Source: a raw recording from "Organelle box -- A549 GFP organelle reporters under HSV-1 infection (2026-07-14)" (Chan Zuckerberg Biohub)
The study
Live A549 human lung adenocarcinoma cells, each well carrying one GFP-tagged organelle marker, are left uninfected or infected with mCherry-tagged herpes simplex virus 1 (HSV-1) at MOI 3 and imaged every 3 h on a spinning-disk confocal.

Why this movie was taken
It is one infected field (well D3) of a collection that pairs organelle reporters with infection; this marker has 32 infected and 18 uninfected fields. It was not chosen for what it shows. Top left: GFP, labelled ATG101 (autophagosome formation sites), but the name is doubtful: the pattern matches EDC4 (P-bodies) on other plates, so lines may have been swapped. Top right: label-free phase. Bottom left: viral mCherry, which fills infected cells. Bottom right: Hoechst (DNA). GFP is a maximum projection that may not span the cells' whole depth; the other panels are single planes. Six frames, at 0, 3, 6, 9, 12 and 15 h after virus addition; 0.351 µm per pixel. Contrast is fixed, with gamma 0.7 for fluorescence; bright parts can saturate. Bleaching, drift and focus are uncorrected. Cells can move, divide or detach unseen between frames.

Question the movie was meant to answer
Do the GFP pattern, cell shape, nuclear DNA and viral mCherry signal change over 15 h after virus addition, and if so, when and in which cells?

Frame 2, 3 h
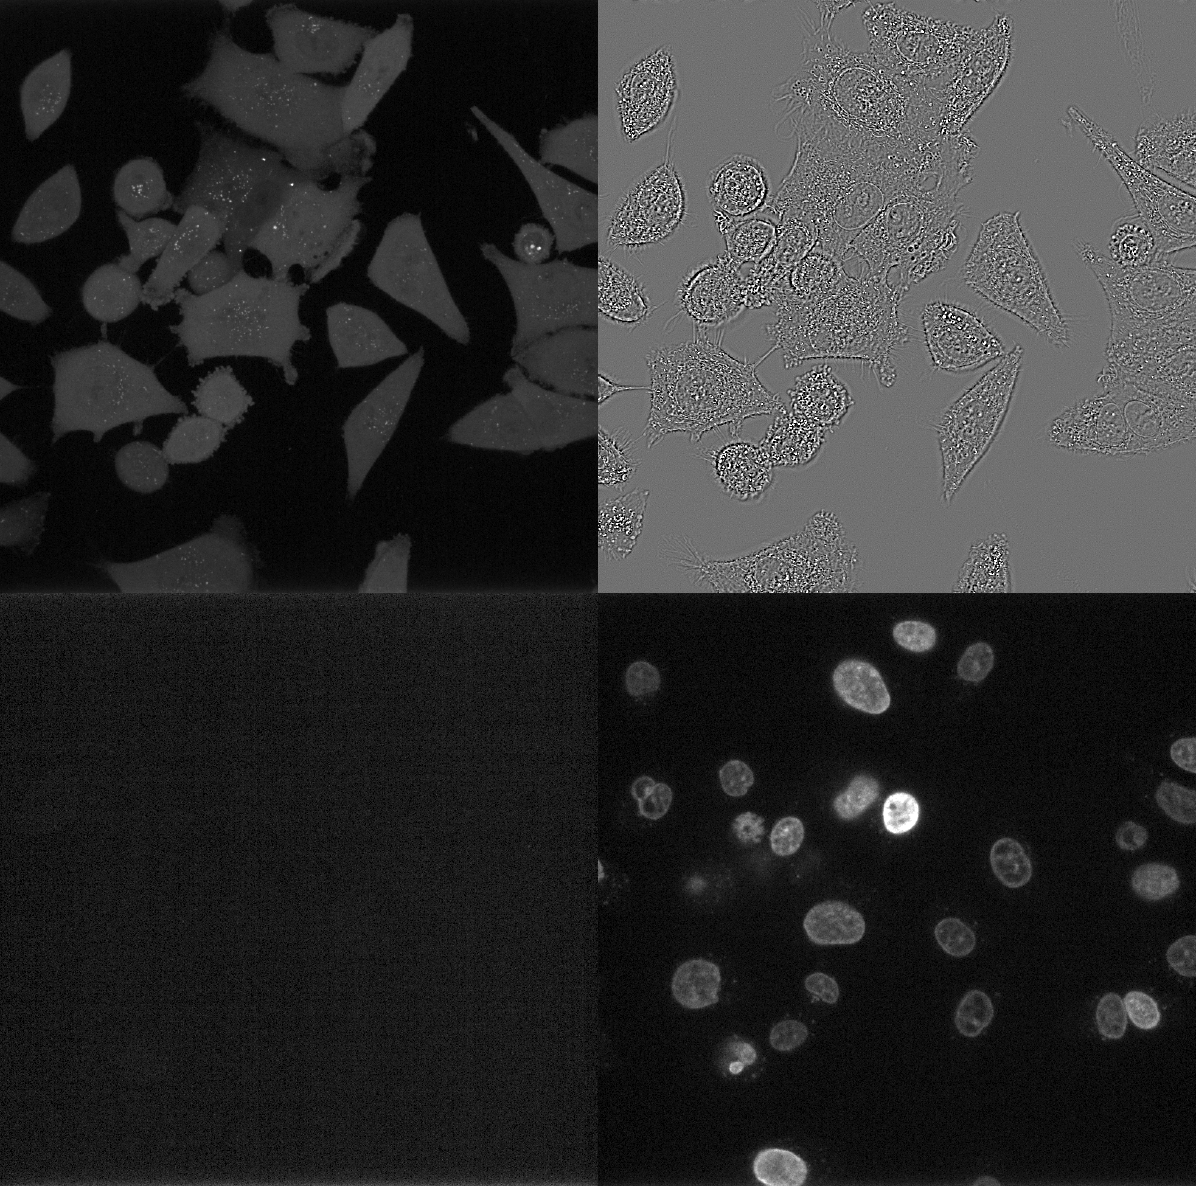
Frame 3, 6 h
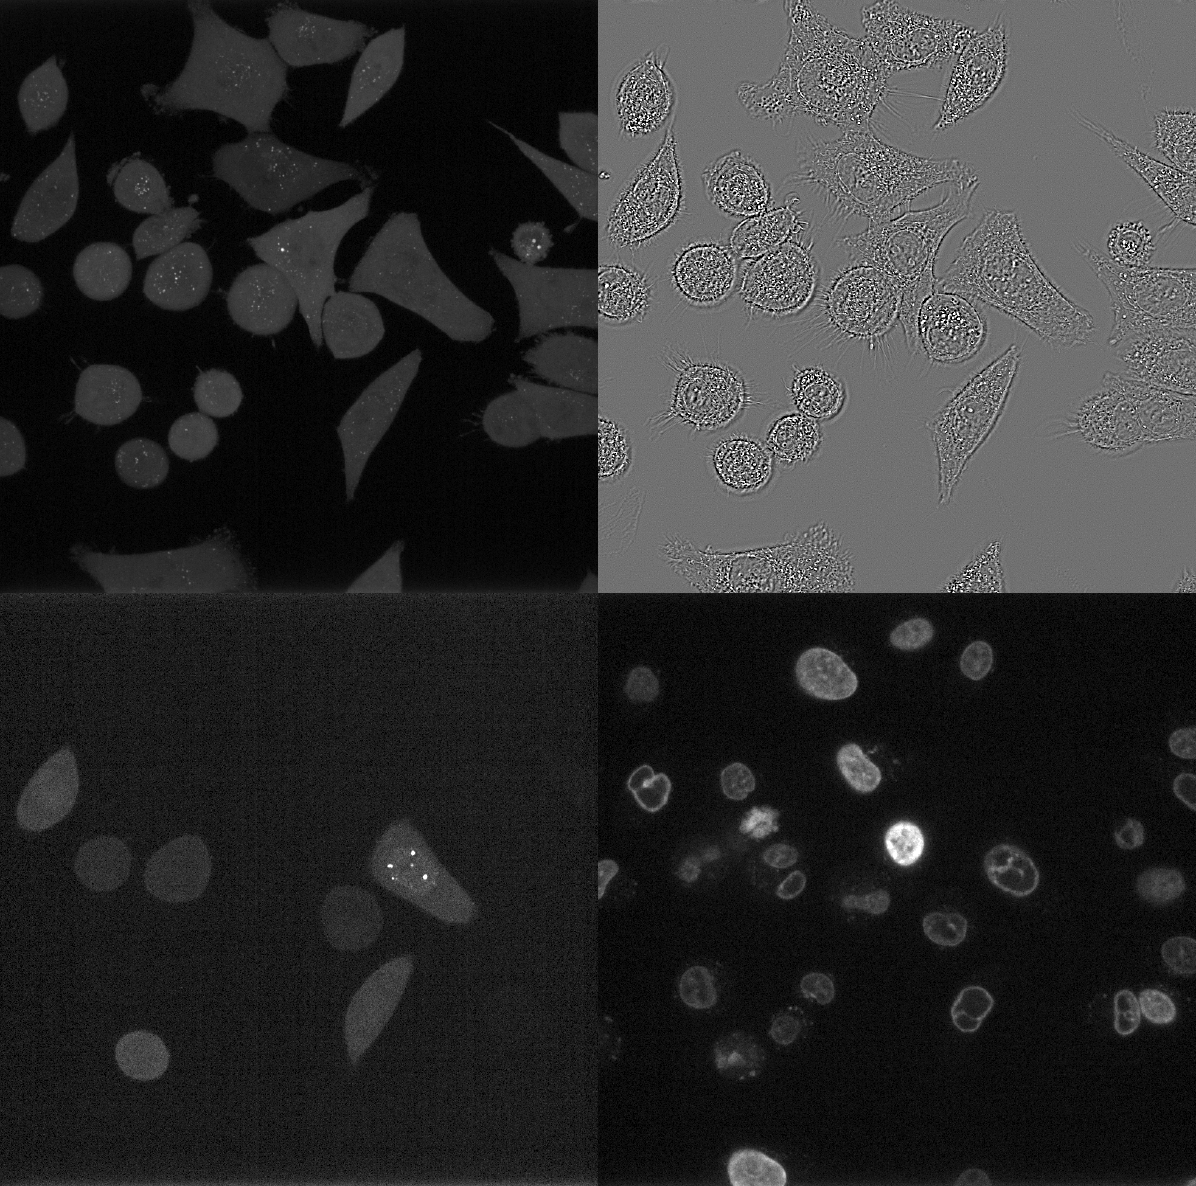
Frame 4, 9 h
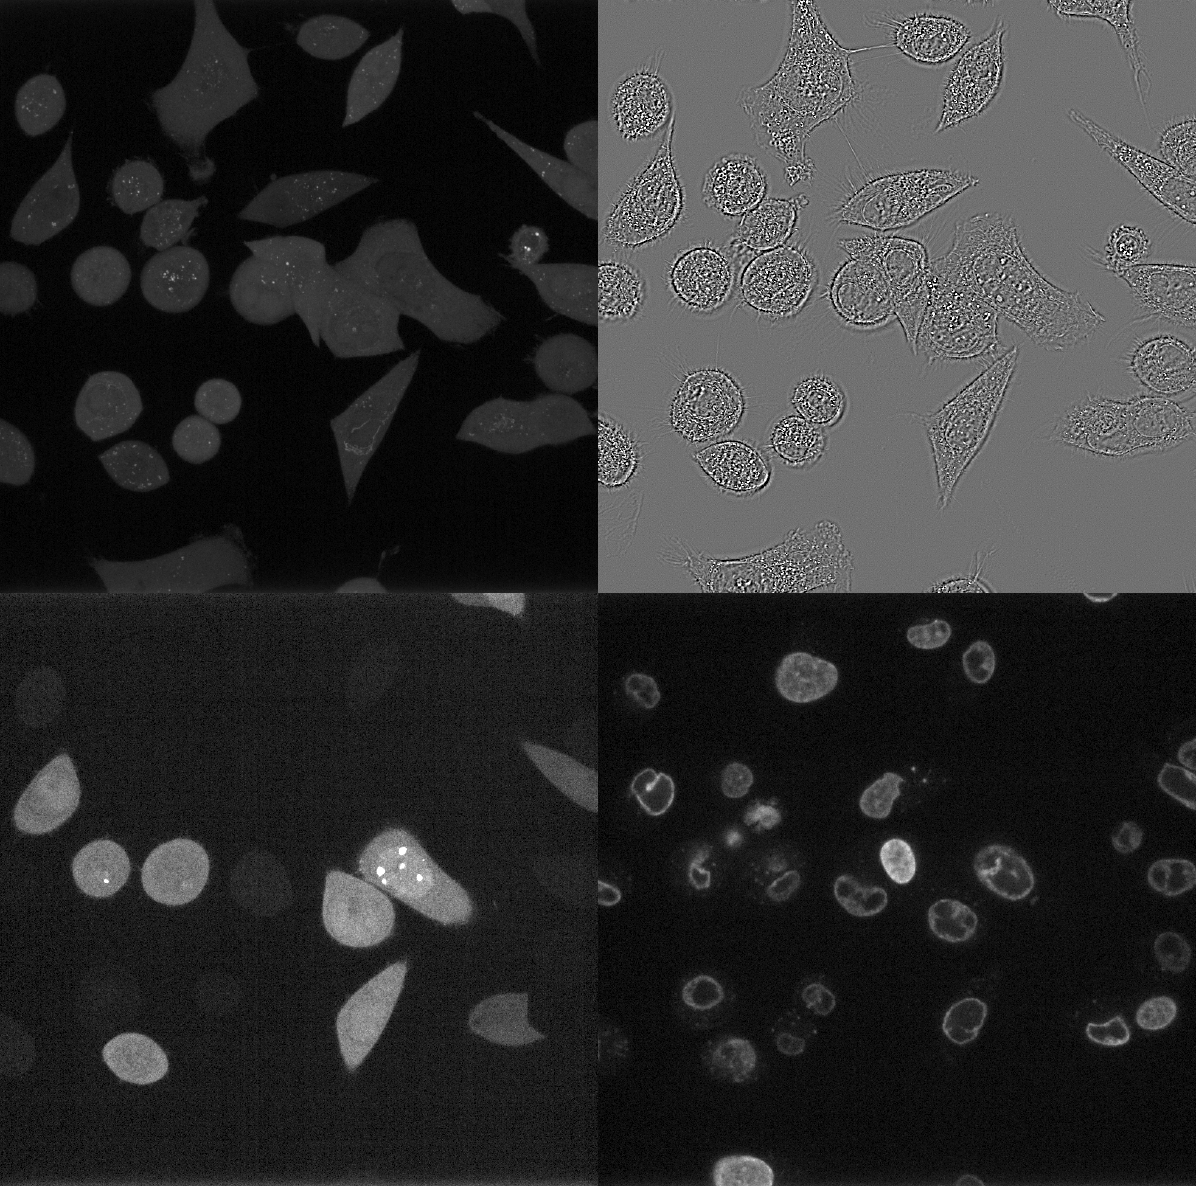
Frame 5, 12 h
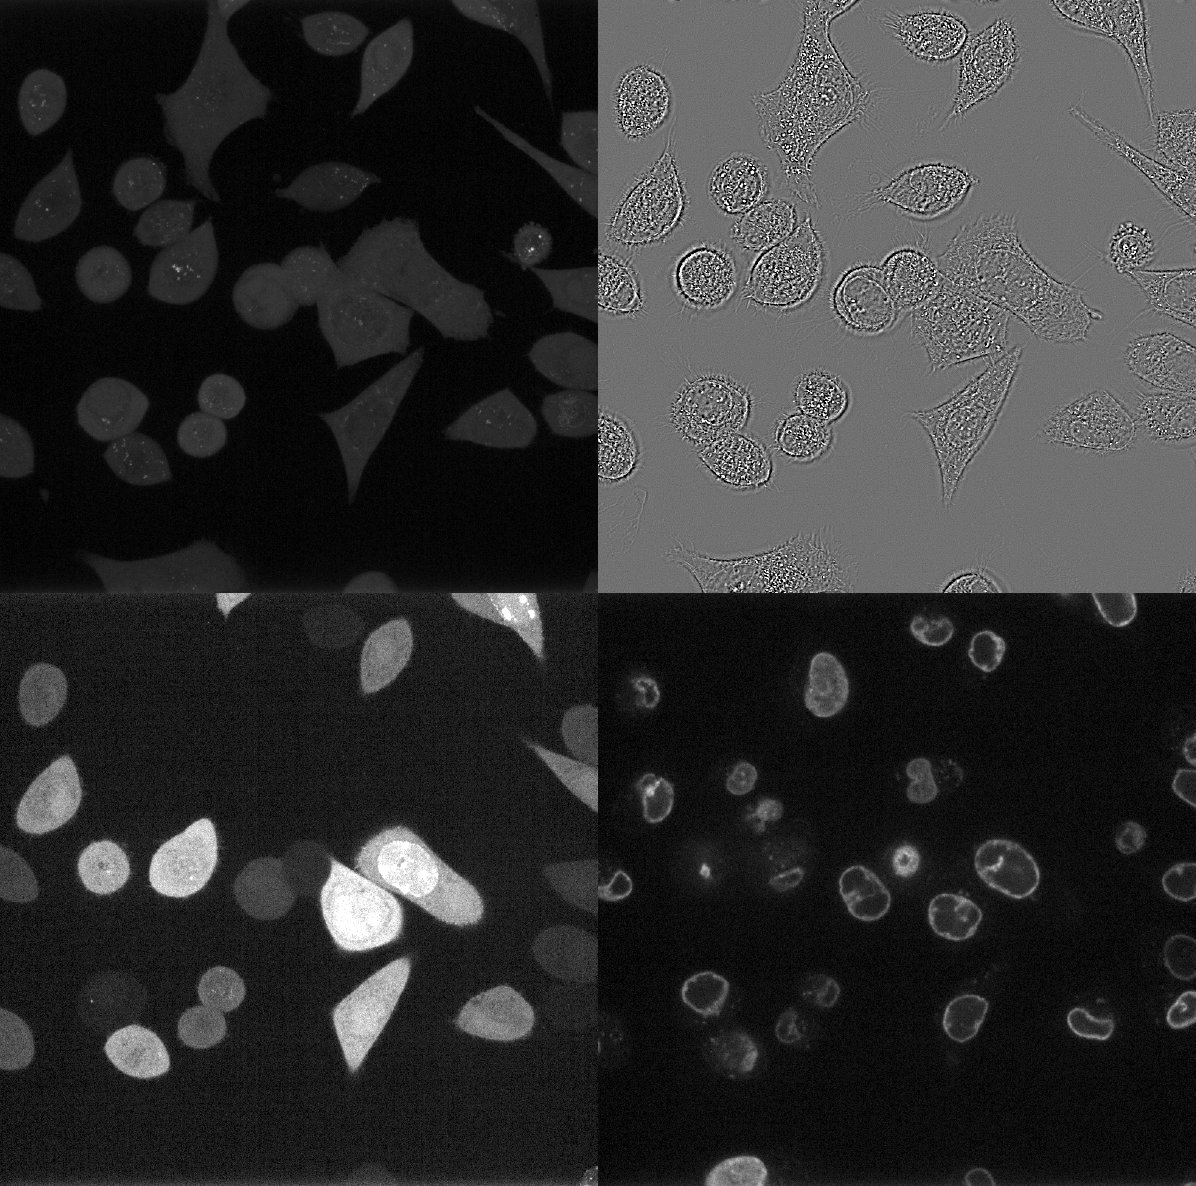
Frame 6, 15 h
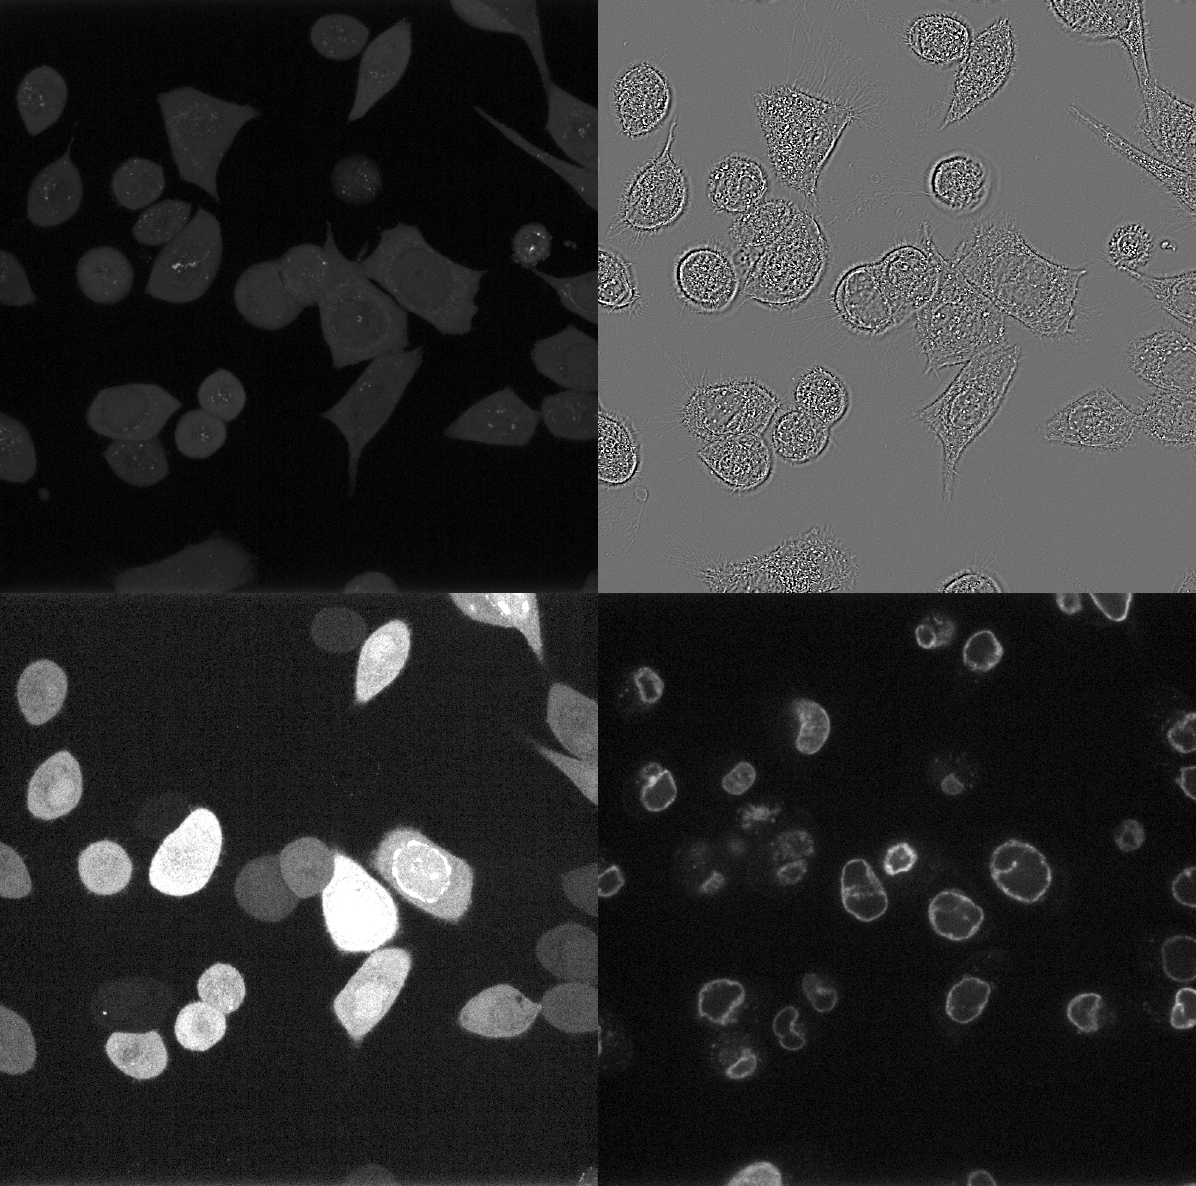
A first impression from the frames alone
One nucleus passes through three viral-protein patterns: few large foci, nuclear fill, then a broken peripheral band. Seen: about four compact mCherry foci over the nucleus at 6 h enlarge by 9 h, give way to a bright nucleus with small dark gaps at 12 h, and become a broken rim band around a dimmer interior at 15 h, as Hoechst thins to the rim and the nuclear profile grows. Established: HSV-1 replicates DNA and assembles capsids in the nucleus, and capsids leave through the envelope. Inference: assembly sites may merge and their product then move to the margin. The background does not name the tagged protein, so the sequence itself could help identify it. Saturation and a single focal plane limit the 12 h reading.

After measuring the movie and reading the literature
One nucleus: viral spots, then fill, then rim
In one herpes-infected cell the red viral label first forms a few bright spots in the nucleus, then fills it, and by 15 hours forms a broken band at the nuclear edge; spots were found in 29 tracked nuclei in four films, but only this 1 showed the whole sequence.

The decisive tests are missing. There is no z-stack, no named tag, no photobleaching, and frames are 3 h apart. What follows is a described sequence in one nucleus, not a mechanism.

The sequence is there. The cell has no mCherry above background at 0 and 3 h, a few compact nuclear foci at 6 h, larger foci at 9 h, a filled nucleus at 12 h and a broken peripheral band at 15 h. At 15 h 49% of rim pixels are clipped against 1% of the middle; at 12 h the figures are 28% and 17%. mCherry's own outline gives the same edge and interior values. Five other sampled cells did not lose signal over the same interval, so a field-wide loss is not the cause.

Some measurements speak against a strong reading. A stricter sector test scores the band only 7 of 12, partly through clipping, and a focus-free nucleus scores 10 of 12. Breaks in the band do not follow Hoechst (r = -0.10), and pixel correlation with Hoechst is only 0.26. Clipping exaggerates focus growth. The mCherry and Hoechst images are single planes, so a tilt or height change could contribute. The steady Hoechst outline, sharpness and strand make this unlikely as the whole cause. The maximum projection affects only GFP.

Repetition is limited. Across four infected movies 29 tracked nuclei had foci and 22 were followed; 3 of 22 then filled, one of them tentatively, and only the original formed a band. Two uninfected movies had none. The focus-bearing share of positive nuclei was 14-50% per frame from 9 h in the three other infected movies. One D3_13 cell went from foci to fill, after which its nucleus collapsed or left focus; C3_1 cells kept round foci near the edge.

The tag is unknown: the record says only that mCherry fills cells. Tagged VP26 fits the foci, because such fusions form nuclear aggregates (PMC3432071). It also fits late signal at the margin: the nearest study, PMC8673650, found VP26-mCherry capsids increasing in marginal chromatin at 12 h. Regulatory and tegument proteins remain possible. The sequence cannot by itself identify the protein.

The first reader's merging of assembly sites is not supported: no merging was seen, and similar bodies are considered dead-end aggregates (PMC4664988). Movement to the margin is untested; synthesis at a new place fits equally. What remains new is one nucleus passing through three patterns whose parts are known. Learning the tag, then z-stacks every 10-15 min with photoconversion of foci, would decide it.

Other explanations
1. Another plane of the same fill. Decisive test (z-stack) cannot be run: mCherry and Hoechst are single planes and their sharing a plane is not stated. Against: outline 390 and 398 µm², equally sharp Hoechst rim at 12 and 15 h (peaks 26.6 and 26.4), same chromatin strand. About 10%.
2. Display clipping and gamma. Against: the unclipped interior falls at 15 h and the 12 h rim is only 28% saturated. Clipping does hide true rim strength and 12 h detail and exaggerates focus growth. As sole cause about 3%.
3. Free mCherry excluded by chromatin. Against: foci, and a band within the chromatin layer. For: the record's wording and the diffuse majority. About 10% for this cell.
4. ICP4-like protein in coalescing replication compartments (PMC8123221). For: nuclear bodies that enlarge. Against: foci stay compact in much larger chromatin-free areas, much cytoplasmic signal, late band. About 15%.
5. Tegument or egress protein with a rim stage. Not excluded, about 20%.
6. Bleed-through. Against: uninfected movies show no foci. Under 2%. One B3_4 nucleus did pass the positive-signal cut in two frames, without foci.

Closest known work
Nearest: PMC8673650 (passages opened), HSV-1 VP26-mCherry with Hoechst in live Vero cells at 4, 8 and 12 h. Same: chromatin margination, label in chromatin-empty nucleus, more capsids in marginal chromatin at 12 h. Differs: different cells at each time, single capsids resolved, and no foci-fill-band series in the passages read. Left as new: the three patterns in order in 1 followed nucleus.
PMC3432071 (passages opened): tagged VP26 forms nuclear aggregates depending on tag, cell type and stage; they often lack capsids and are not replication compartments. Differs: no later fill and band in passages read.
PMC4664988 (passages opened): review calling such bodies dead-end aggregates, against the first reader's 'assembly sites'.
PMC8123221 (passages opened): EYFP-ICP4 compartments fuse and grow; no late band in passages read.
PMC5977239 (passages opened): HSV-2 VP26-mNeonGreen in nucleus, cytoplasm and membrane; no such series in the passages read.
PMC5378911, PMC6832731, PMC5473834, PMC10373338 (abstracts only): chromatin margination and capsid passage.

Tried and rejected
- Tests that cannot be run: z-stacks, tag identity, photobleaching or photoconversion, frames closer than 3 h.
- Band breaks v Hoechst gaps by angle: r = -0.10. Chromatin channels not supported.
- Pixel correlation of mCherry with Hoechst at the 2 px shift: 0.00, 0.10, 0.02, 0.26 at 6, 9, 12, 15 h: weak even at 15 h.
- Strict 12-sector rim test: original nucleus 7 of 12; a focus-free nucleus 10 of 12. Not specific.
- Rim index: highest was the C3_1 spindle nucleus, 1.18 to 1.74 from peripheral foci; original nucleus 1.12; edge-cut main cell 1.10.
- The whole-cell focus counter picks up overlaps and bright nuclei; not used for counts. The nucleus counters miss nuclei that are cut, faint or merged.
- Hoechst rim-to-interior ratio in a check failed (nan); a check profiles replace it.

